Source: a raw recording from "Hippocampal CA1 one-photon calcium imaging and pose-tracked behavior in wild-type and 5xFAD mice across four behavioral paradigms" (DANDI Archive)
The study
The authors image dorsal CA1 of freely moving mice with a head-mounted miniscope through a GRIN lens, in three open-field paradigms and a contextual fear task, alongside tracked behaviour. Some paradigms compare wild-type with 5xFAD mice, and saline with MK-801.

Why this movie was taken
It is one of many sessions collected to relate CA1 activity to place, movement, objects and context. Wild-type male mouse H02, 6 months old, explores a 44 x 44 cm arena with four fixed objects, day 3 of 4; no drug is stated. GCaMP6s brightens as calcium rises in active neurons. Left: fluorescence at fixed contrast. Right: local dF/F above each pixel's 30th percentile, diffuse background removed, black 0 to white +61.6%; field-wide changes show only on the left. The 169 frames span 59.52 s, starting 37 s into the session; each averages 7 camera frames (about 0.35 s), so fast events are blurred. Pixels 2.33 µm. The authors motion-corrected the video; lossy compression leaves blocky texture. The animal is not shown. Scored behaviour: in a corner 13.9-23.0 s; centre 28.1-31.4, 32.4-34.4 and 48.0-57.6 s; object visits at 3.2-3.8, 32.8-33.8 and several from 49.1 to 57.0 s; fastest (12-15 cm/s) about 4-8 s.

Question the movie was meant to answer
Where and when does calcium change in the CA1 field as the mouse explores, and does it relate to position, speed or objects?

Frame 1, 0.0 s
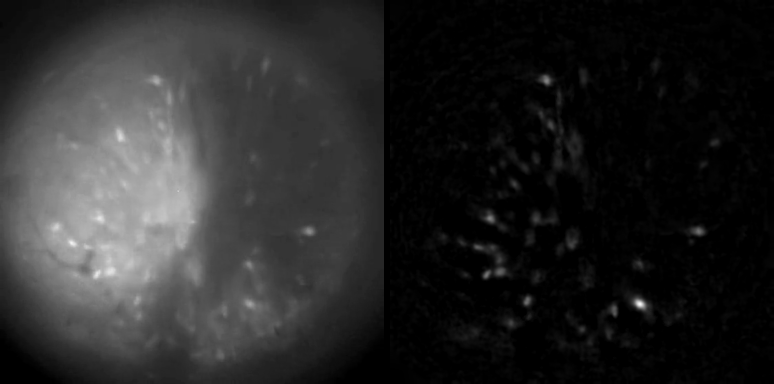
Neurons of dorsal CA1, probably mostly pyramidal cells, the hippocampus's main output, are seen here through a GRIN lens while the mouse, almost still, is by the arena wall. The indicator's general-purpose CAG promoter does not select pyramidal cells, so some lit cells may be interneurons. In other work, many pyramidal cells act as place cells: entorhinal and CA3 inputs converge on their dendrites, and a cell fires bursts when the animal crosses its place field, with interneurons keeping most neighbours silent. Each burst opens voltage-gated calcium channels, and GCaMP6s reports the calcium rise, fading over a second or more, so a lit soma records recent firing rather than single spikes. The session asks whether these transients follow position, speed or the four objects, by now probably familiar on day 3.

At this moment activity is sparse and distributed. A few dozen compact, soma-sized spots stand above their own baselines, mostly weakly, while much of the field is quiet. The strongest dF/F belongs to one neuron in the dimmer half of the tissue; a looser group of moderately active cells lies in the brighter half. One cell there appears ring-like, as expected if the indicator is largely excluded from the nucleus. The bright-dim divide itself probably reflects uneven expression, focal depth or overlying tissue and vessels, not different firing. One frame cannot show whether these cells are rising or decaying.

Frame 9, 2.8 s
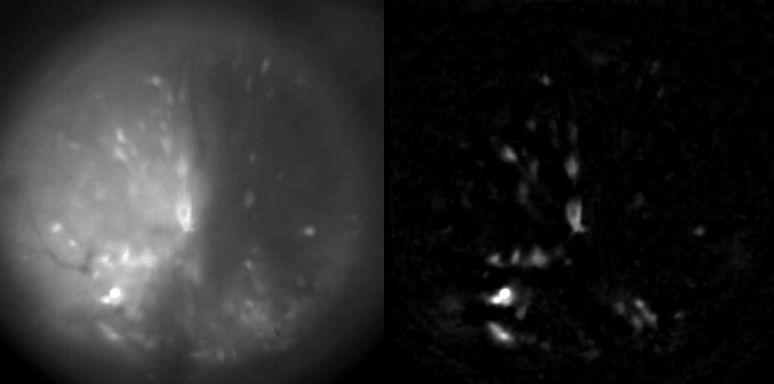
The active set turns over within three seconds: CA1 neurons fire in sequence rather than together. The strongest cell at the start, in the dimmer tissue, loses much of its calcium signal, as do many of the weakly active cells, probably because their bursts have ended. Meanwhile a neuron low in the brighter half rises from about 1.1 s and stays intense through 2.8 s, which suggests continued spiking added to GCaMP6s's slow decay.

Along the bright-dim border an elongated cell lights by 1.1 s, then a neighbour at 1.8 s with a dark centre, probably its indicator-poor nucleus, and branching processes. Those branches, probably dendrites, fade by 2.5 s while the soma stays bright, consistent with faster calcium clearance in thin processes. At 2.8 s a row of cells brightens within one frame, suggesting shared input. This comes just before the scored object visit at 3.2 s, but one coincidence cannot separate approach, place and object coding.

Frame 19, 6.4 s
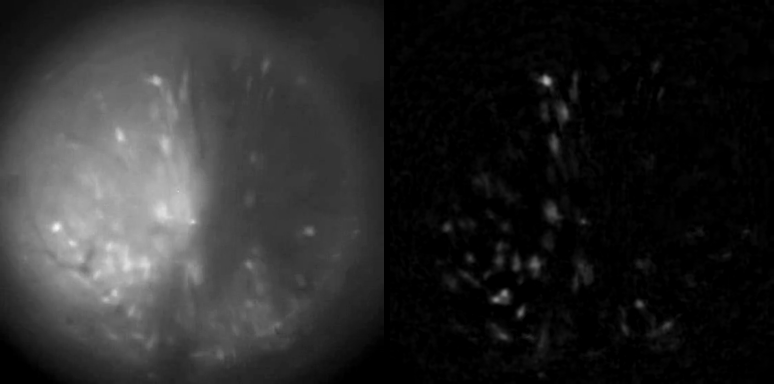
CA1 stays strongly active into the fast run and quiets only late in it. Active area and local transients are greatest near 4.3 s, and diffuse glow peaks at 5.0 s, while the mouse averages about 15 cm/s; by 6.4 s, still running, the active area has fallen to about a third. The intense neuron low in the brighter half holds to about 4.6 s, then fades over some two seconds, consistent with its burst ending and GCaMP6s unloading calcium. As its glare falls, adjoining active spots become distinguishable, so the earlier "single" neuron was probably a small cluster. The dark-centred border cell is nearly gone by 4.6 s.

The dimmer-half neuron that was strongest at the start fires again: its calcium doubles at 3.2 s, as the mouse reaches the object, and stays high to 4.3 s, beyond the visit. Another cell beside the fading cluster brightens by 4.6 s. An oblique process lights at 3.9-4.6 s, followed at 5.3 s by a compact soma at its lower end. This could be dendritic calcium preceding somatic firing, or two overlapping cells.

Running therefore does not silence CA1 here. Leaving place fields is one plausible explanation for the late quietening.

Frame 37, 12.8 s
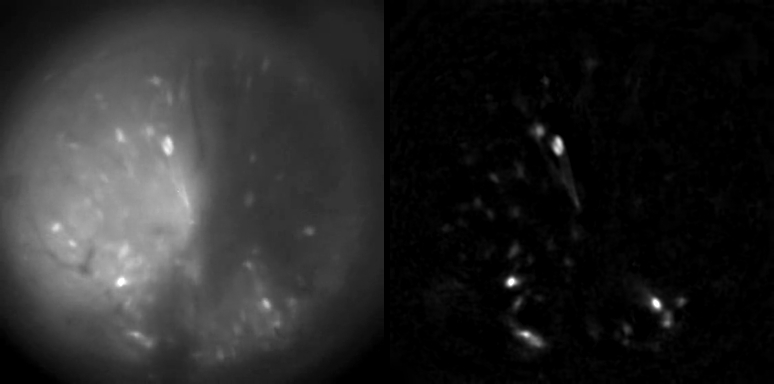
CA1 shifts from weak activity in many cells to strong bursts in a few. Through 9.6 s the transients are modest and keep changing cells. One neuron low in the brighter half then peaks near 10.3-10.6 s and fades as its neighbour flares by 11.3-11.7 s, a handoff within about 50 µm.

By 11.7 s a weakly active border neuron brightens intensely along with a process running from its soma, probably a dendrite carrying calcium from back-propagating spikes or local dendritic events. At 12.8 s it is dimming and its darker centre shows; a second soma beside it is now lit, and two processes converge in a V, probably one from each cell. A neuron in the dimmer half also stays bright.

These bursts follow the fast run and precede the scored corner stay, with the mouse moving slowly along the wall, so place coding is possible but unproven. The diffuse glow, probably summed neuropil and out-of-focus cells, falls after about 7.4 s as the mouse slows from about 12 to 3 cm/s. The strongest local bursts therefore come when the field as a whole is dimming, so the two signals need not share a cause.

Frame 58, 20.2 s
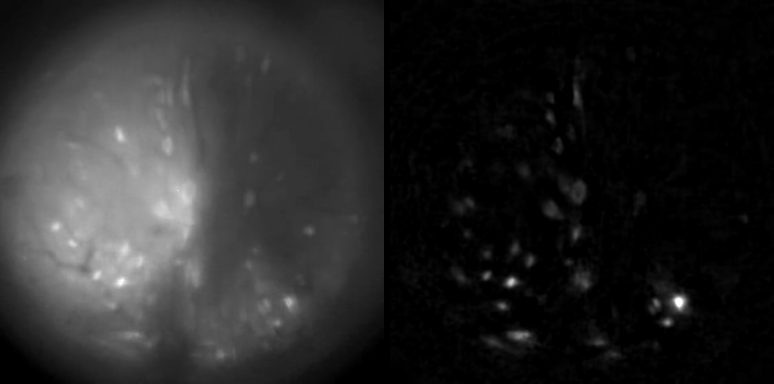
Within the corner stay, CA1 keeps changing most of its active set, so remaining in one zone does not hold one ensemble on. The border neuron fires again: it had sunk to a dimmer soma by 13.1-13.5 s, but jumps back to full intensity at 13.8 s, as the mouse enters the corner, and its process relights with it. It holds to 14.9 s. By 15.6 s the process has lost about two thirds of its signal while the soma keeps nearly four fifths, again fitting faster calcium clearance in a thin dendrite; a faint ring remains by 20.2 s.

In the dimmer half, one neuron fades from 14.2 to 16.3 s and a close neighbour lights at 17.0 s and rebounds at 18.8 and 20.2 s, so it is probably spiking repeatedly. One compact brighter-half neuron, lit before the corner, persists with rebounds near 18 and 20 s, while another flares at 16.3 s and is down by 17.7 s.

At 16.7 s a broad border body appears within one frame with a process tapering below it, weakens, then rises again at 19.8-20.2 s with others, its dark centre now visible, so it is at least partly in focus. Small movements, heading or replay during pauses could drive this turnover; the movie cannot distinguish them.

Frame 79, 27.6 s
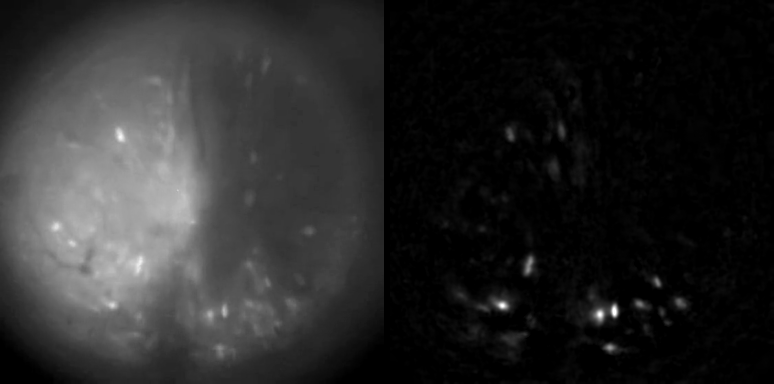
CA1's active set changes again as the mouse leaves the corner (23.0 s) and follows the wall toward its centre entry at 28.1 s. Several cells gain calcium together just after the corner: at 23.4 s the fading dimmer-half neuron rebounds to about twice its level, so renewed spiking interrupts GCaMP6s's decay; a compact brighter-half neuron first lit at 21.3-21.6 s also recovers; and a neuron at the field's lower edge flares. The lower-edge neuron decays to half, bursts again at 25.2-26.2 s and is weaker by 27.6 s. An elongated brighter-half body peaks at 26.6 s and is fading by 27.6 s.

Two adjacent cells low in the dimmer half flare in turn, the first at 26.6-26.9 s and the second by 27.6 s, when one in the brighter half also lights. Shared input on approaching the centre is plausible, but place, heading and chance remain open.

Border cells and processes brighten at 23.7-24.4 s, weaken, and return around 26 s. The diffuse glow rises about 7% between 25.5 and 26.9 s as the mouse speeds up to about 10 cm/s, which suggests wider neuropil or out-of-focus activity, though blood flow or illumination could also change it.

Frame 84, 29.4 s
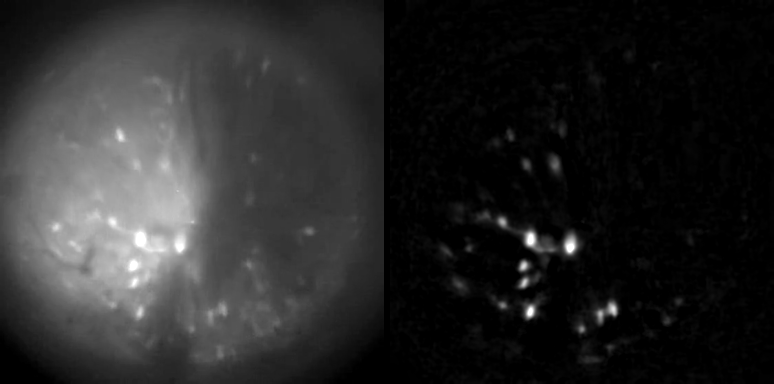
CA1 recruits a cluster of cells almost together just after the mouse enters the centre (scored from 28.1 s). First, a border neuron with a tapering process brightens at 28.3 s and declines by 29.4 s, while the previous burst low in the brighter half fades after 28.0 s.

At 29.1 s, a border soma barely visible one frame earlier becomes intense, along with a curved process and a chain of spots running into the brighter half; the chain's nearest soma strengthens by 29.4 s. Two stacked cells below also flare, while another, rising since 28.7 s, intensifies. The process could be one neuron's dendrite passing other cells, or overlapping neurites; a line joining somas does not show a synapse. Pyramidal apical dendrites usually run out of the cell layer, so an interneuron or tilted tissue is possible.

Shared entry-related input is plausible. A focus change is unlikely to explain the flare: the diffuse glow is still at its local peak when these cells appear at 29.1 s, the field does not shift, and only the named cells jump. The glow falls afterwards. Low in the dimmer half, the two-cell pair largely persists.

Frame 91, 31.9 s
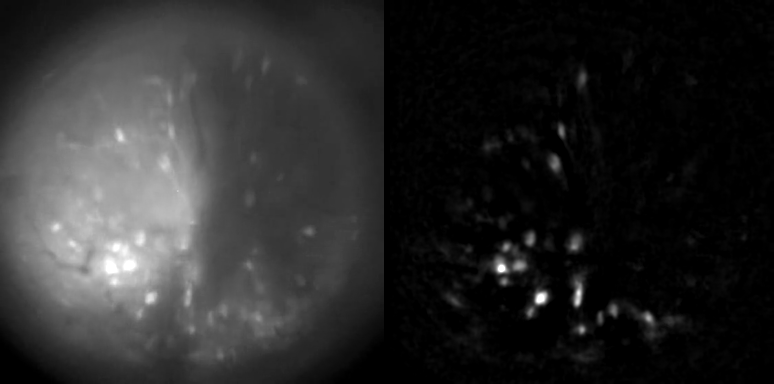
CA1 replaces the centre-entry ensemble with another local one as the mouse leaves the scored centre (31.4 s) for the wall. The border soma fades first, from 29.8 s, while the chain's nearest soma stays intense until 30.5 s. These different time courses suggest separate neurons, perhaps sharing input briefly. Their connecting processes are nearly gone by 31.2 s, ahead of that soma, as expected if thin neurites clear calcium faster.

Several weak cells appear among the fading ones by 31.2 s, and by 31.9 s one is intense. Beside the bright low neuron, a neighbour rises at 31.5 s and overtakes it, another handoff over a short distance. An elongated border body also flares, and one more cell lights in the dimmer half. A border body lights at 31.5 s about 10 µm from the fading border soma, with no shift of the field, so it is probably an overlapping neighbour rather than that soma spiking again.

Reaching new place fields, or approaching the object visited at 32.8 s, could drive this switch; one passage cannot separate them.

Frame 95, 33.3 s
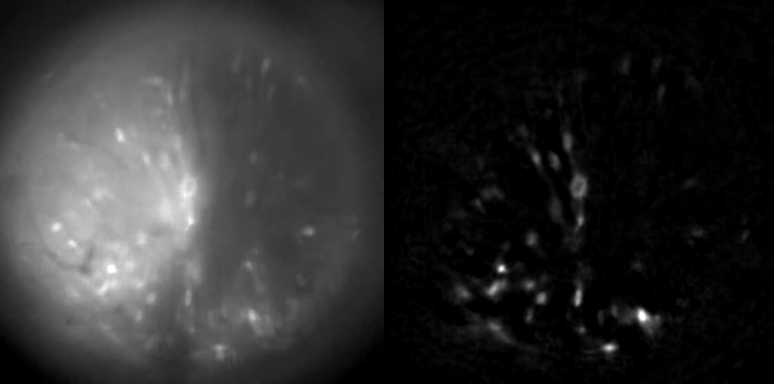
CA1 replaces the fading ensemble with a border-centred one as the mouse re-enters the scored centre (32.4 s) and revisits the object it investigated at 3.2 s (from 32.8 s). A low neuron in the dimmer half strengthens first, by 32.2 s, and remains intense, so its calcium rise precedes both scored events. At 32.6 s a border soma appears within one frame, with a process below it carrying a brighter spot. The soma peaks near 32.9 s as a clear ring, consistent with active cytoplasm around an indicator-poor nucleus, then weakens. It lies where the dark-centred border body lit in the corner stay (16.7-21.6 s), so it is probably the same cell, and it was quiet at the first visit to this object.

Meanwhile the two intense neurons low in the brighter half decay at different rates, and weaker neighbours emerge below one of them. By 33.3 s an oblique process has lit, and the lower-edge neuron that fired at 23-28 s bursts again. Diffuse glow also grows around the border, suggesting added neuropil or out-of-focus activity. Staggered onsets, and a different ensemble from the first visit, argue against one common object-triggered response, but place and approach remain confounded.

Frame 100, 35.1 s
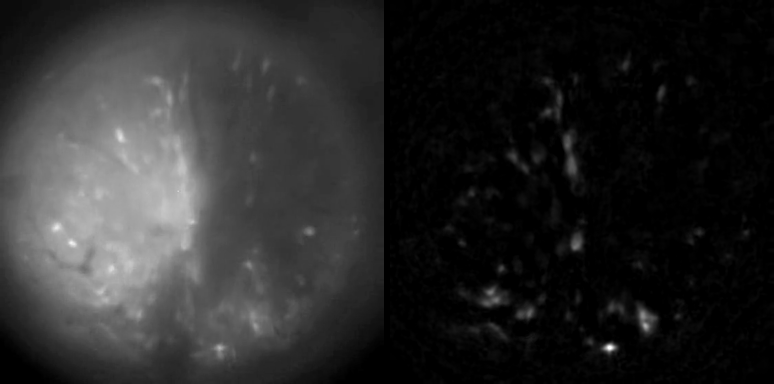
CA1 lets much of the previous ensemble decay as the mouse ends its object visit (33.8 s) and leaves the scored centre (34.4 s), while a few neurons take over. The border ring soma fades to a trace over about two seconds without rebounding, losing about two thirds of its signal each second, consistent with its burst ending and GCaMP6s unloading calcium. The spotted process below it also dims, but the one above persists and broadens by 34.7 s. Rapid dendritic clearance therefore cannot explain every process here: this one may belong to the cell above, or carry fresh activity of its own.

Below the ring, the border body that lit briefly at 31.5 s re-emerges at 34.4 s, peaks at 34.7 s and then weakens, another local handoff. In the dimmer half, activity spreads from the low neuron to an adjoining body at 33.7 s, and both later decline, whereas the lower-edge cell stays intense beyond the visit, probably through continued spiking. Diffuse glow falls too, by about 7%, suggesting less summed activity. Leaving place fields or disengaging from the object could both produce this.

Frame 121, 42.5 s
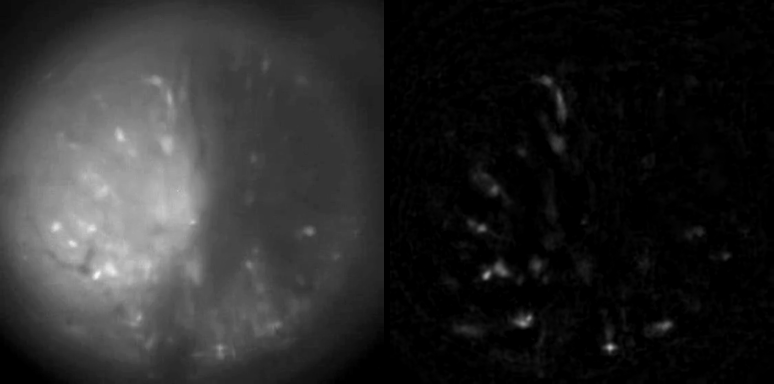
CA1 produces strong bursts while the mouse follows the wall, cutting one corner (36.8-37.5 s) and visiting no object, so they require neither the centre nor an object. The strongest is a border neuron that goes from dark to intense at 36.5 s, peaks at 36.8 s and is almost gone by 39.0 s, with a compact cell beside it lighting in the same frame. A neuron low in the brighter half has already flared at 35.8-36.1 s; it decays, and activity there recovers at 40.0-41.8 s, although the glow is then centred on tightly packed neighbours.

By 39.0 s two compact cells join a survivor near the border in an arc, with a faint neurite between the new pair. Shared input is plausible; a synapse is not shown. A border soma then carries a tapering process at 41.1 s, probably a dendrite, and both fade by 42.5 s, as a curved process strengthens farther up the border.

The lower-edge cell decays by 35.8 s, jumps back at 36.5 s with the border burst, decays again, and jumps once more at 40.4 s. Its long brightness is therefore a series of firing episodes bridged by GCaMP6s's slow decay, whether from a pyramidal cell or an interneuron.

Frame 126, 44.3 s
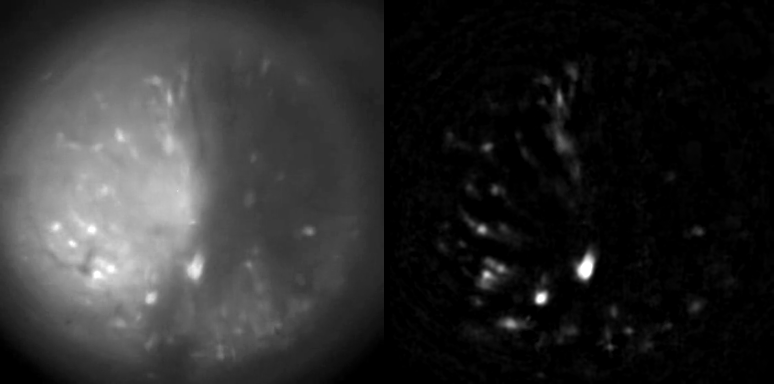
CA1 starts a new strong burst along the border while the mouse is by the wall, away from the objects. A border neuron, faint at 42.5 s, flares within one frame at 42.9 s, with a short tapering process toward the upper border, probably its proximal dendrite. So abrupt a rise fits a burst of closely spaced spikes, perhaps a complex spike burst. The soma then dims and narrows but remains intense at 44.3 s, as expected from slow GCaMP6s decay, with or without a few more spikes.

A compact neighbour appears at 43.2 s, peaks around 43.6-43.9 s and barely weakens. It is the cell that took over low in the brighter half at 31.5 s, as the mouse left the centre, so it is not tied to one event. Its delay suggests sequential recruitment rather than one simultaneous input. The lower-edge cell fades to a trace, so its last firing episode has probably ended.

Farther up the border, an elongated process brightens at 43.2 s and fades by 44.3 s, when several cells low in the brighter half strengthen. Entry into new place fields is plausible, but untested here.

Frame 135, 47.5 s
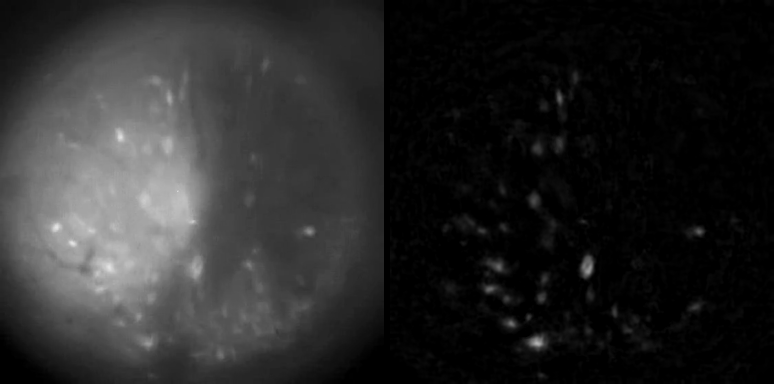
CA1 extends the border burst, then lets most of its ensemble fade just before the mouse enters the scored centre (48.0 s). The intense border neuron swells again at 44.6 s, so more spikes probably interrupted its decay. It then dims over about three seconds to a clear ring, with active cytoplasm around an indicator-poor nucleus, as expected once spiking stops and GCaMP6s unloads calcium.

Recruitment continues around it: small cells low in the dimmer half light together at 44.6 s, two border bodies just above it at 45.0-45.3 s, and a compact cell just below it by 46.1 s. The lower of the two border bodies has a process tapering toward the upper one, probably a proximal dendrite; both fade quickly. The earlier compact neighbour dims, then partly recovers at 46.1 s, suggesting a second, weaker firing episode.

Between 46.8 and 47.5 s many cells dim together while one at the lower edge brightens. The field neither shifts nor blurs and the diffuse glow falls with them, so this is probably a real drop in summed calcium. Leaving shared place fields is plausible.

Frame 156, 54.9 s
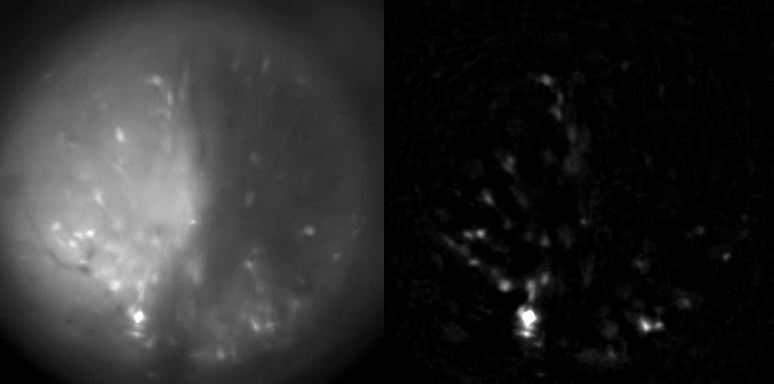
CA1 lets the border ensemble run down, falls to weak activity, then starts its strongest burst of this interval, all while the mouse stays in the scored centre (from 48.0 s) and visits three different objects in turn (49.1-50.7, 51.4-51.9 and 52.5-53.2 s). The border ring neuron decays without rebounding and is gone by 51.0 s, supporting the earlier view that it had stopped spiking. The dimmer-half neuron that dominated the corner stay lights within one frame at 48.2 s, with centre entry and before any object visit, and fades over some two seconds after 48.9 s.

At 51.4 s a neuron low in the brighter half, beside the border, jumps from near baseline to intense as the second of these visits begins. It stays so through 54.9 s, dipping slightly at 53.1-53.5 s and recovering, so it probably spikes repeatedly. The same position lit in the corner at 21.6 s and by the wall at 36.1 s, so it is not a pure object signal. An elongated neighbour just above it, either a dendrite or another cell, joins at 53.5 s but soon dims. A tight cluster low in the dimmer half flares by 53.1-53.9 s, then partly fades.

The third of these visits returns to the object seen at 3.2 and 32.8 s, yet again recruits a different set. Exact position or heading could drive these changes.

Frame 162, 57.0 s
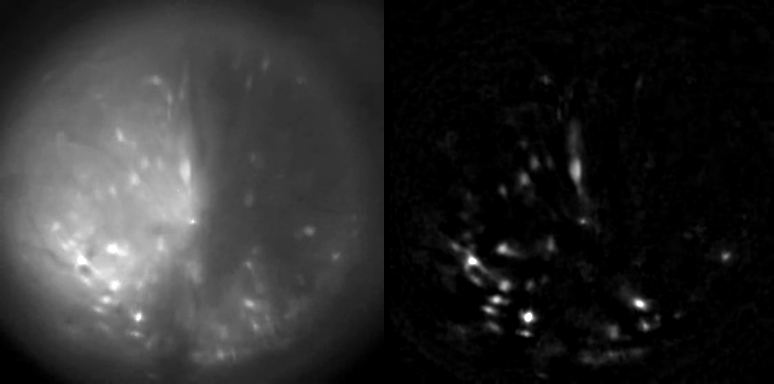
CA1 spreads its activity from one dominant neuron to many cells during the visit to the last of the four objects (55.1-57.0 s), shortly before the mouse leaves the scored centre (57.6 s). The intense neuron beside the border slowly dims, probably as its spiking slackens. At 55.3 s a compact soma flares at the upper end of its elongated neighbour, so that structure was probably a process of this separate cell; the process fades first, again fitting faster clearance in thin neurites.

Recruitment is staggered: at 55.3 s the dimmer-half neuron that was strongest at the start of the recording rises again, stacked cells light beside the intense neuron at 55.6 s, and a brighter-half cell at 56.0 s, which soon weakens. A spindle-shaped border body builds more gradually and flares with tapering processes at 57.0 s. Curved neurites or cells light around a dark gap that was already present, probably a vessel, and one spot becomes intense.

Diffuse glow rises about 8% from 54.6 to 55.6 s, then falls back partway, suggesting a brief increase in wider neuropil or out-of-focus activity. Place, heading and object approach remain confounded.

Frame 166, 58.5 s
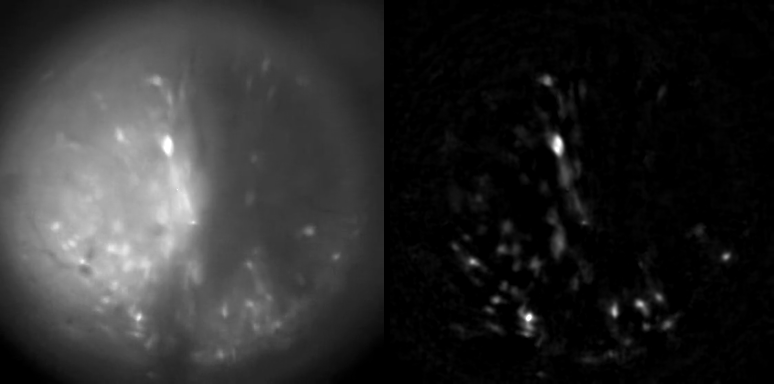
CA1 shifts its strongest new activity back to the border as the mouse leaves the scored centre (57.6 s) for the wall. The spindle-shaped border neuron and its processes hold at 57.4 s, then dim. A compact neuron above it appears at 58.1 s and is intense by 58.5 s, consistent with a dense spike burst, while a long process lights below it along the border. This soma lies where the border neuron burst at 11.0-17.0 s, and the process follows the same course as the one that lit with it then. The pairing recurs without the spindle cell, so the process is probably this neuron's dendrite. The earlier burst also began while the mouse was by the wall, compatible with a shared place, but the wall is long.

In the brighter half, an oblique process reaching toward the intense low neuron lights at 57.4 s, before a soma at its upper end brightens at 57.7 s. Dendritic calcium may have preceded somatic firing, but another cell's neurite could be crossing. A second, tailed soma appears then too, and its lower part dominates by 58.5 s.

The neurites around the dark gap fade, and fresh compact cells light low in the dimmer half at 58.5 s. Leaving the centre could drive this turnover.

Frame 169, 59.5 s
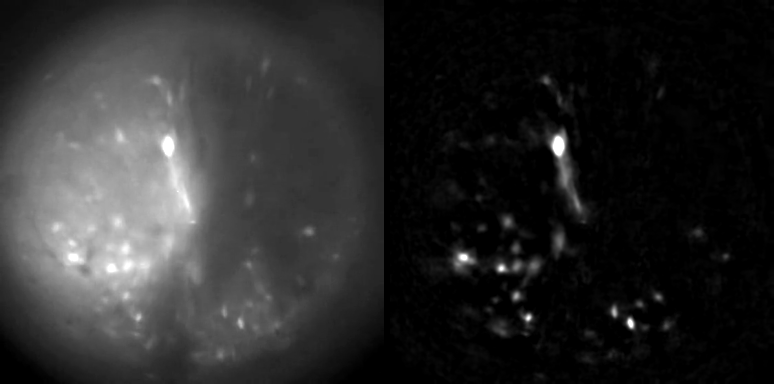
CA1 ends the recording with the border burst held high and new cells recruited, about two seconds after the mouse left the scored centre. The border neuron has reached its plateau by 58.5 s and shows no decay to 59.5 s, so it is probably still firing. The process below it doubles at 58.8 s, about one frame behind the soma, then holds at a level at least as high as in the 11.7 s burst. This fits spikes invading that neuron's dendrite, although overlap is still possible.

Elsewhere recruitment is staggered. In the dimmer half, a cell appears at 58.8 s and overtakes its fading neighbour by 59.2 s, another local handoff. In the brighter half, one soma lights at 58.8 s and dims by 59.5 s; an oblique process near it shows at 59.2 s and weakens as the body at its upper end strengthens. Two more cells flare at 59.5 s, one beside the probable vessel.

Across the minute, ensembles keep changing within and outside zones, yet individual neurons return, this border cell after more than 40 seconds. That is compatible with place coding, but testing it needs repeated passes matched to position, heading and speed.

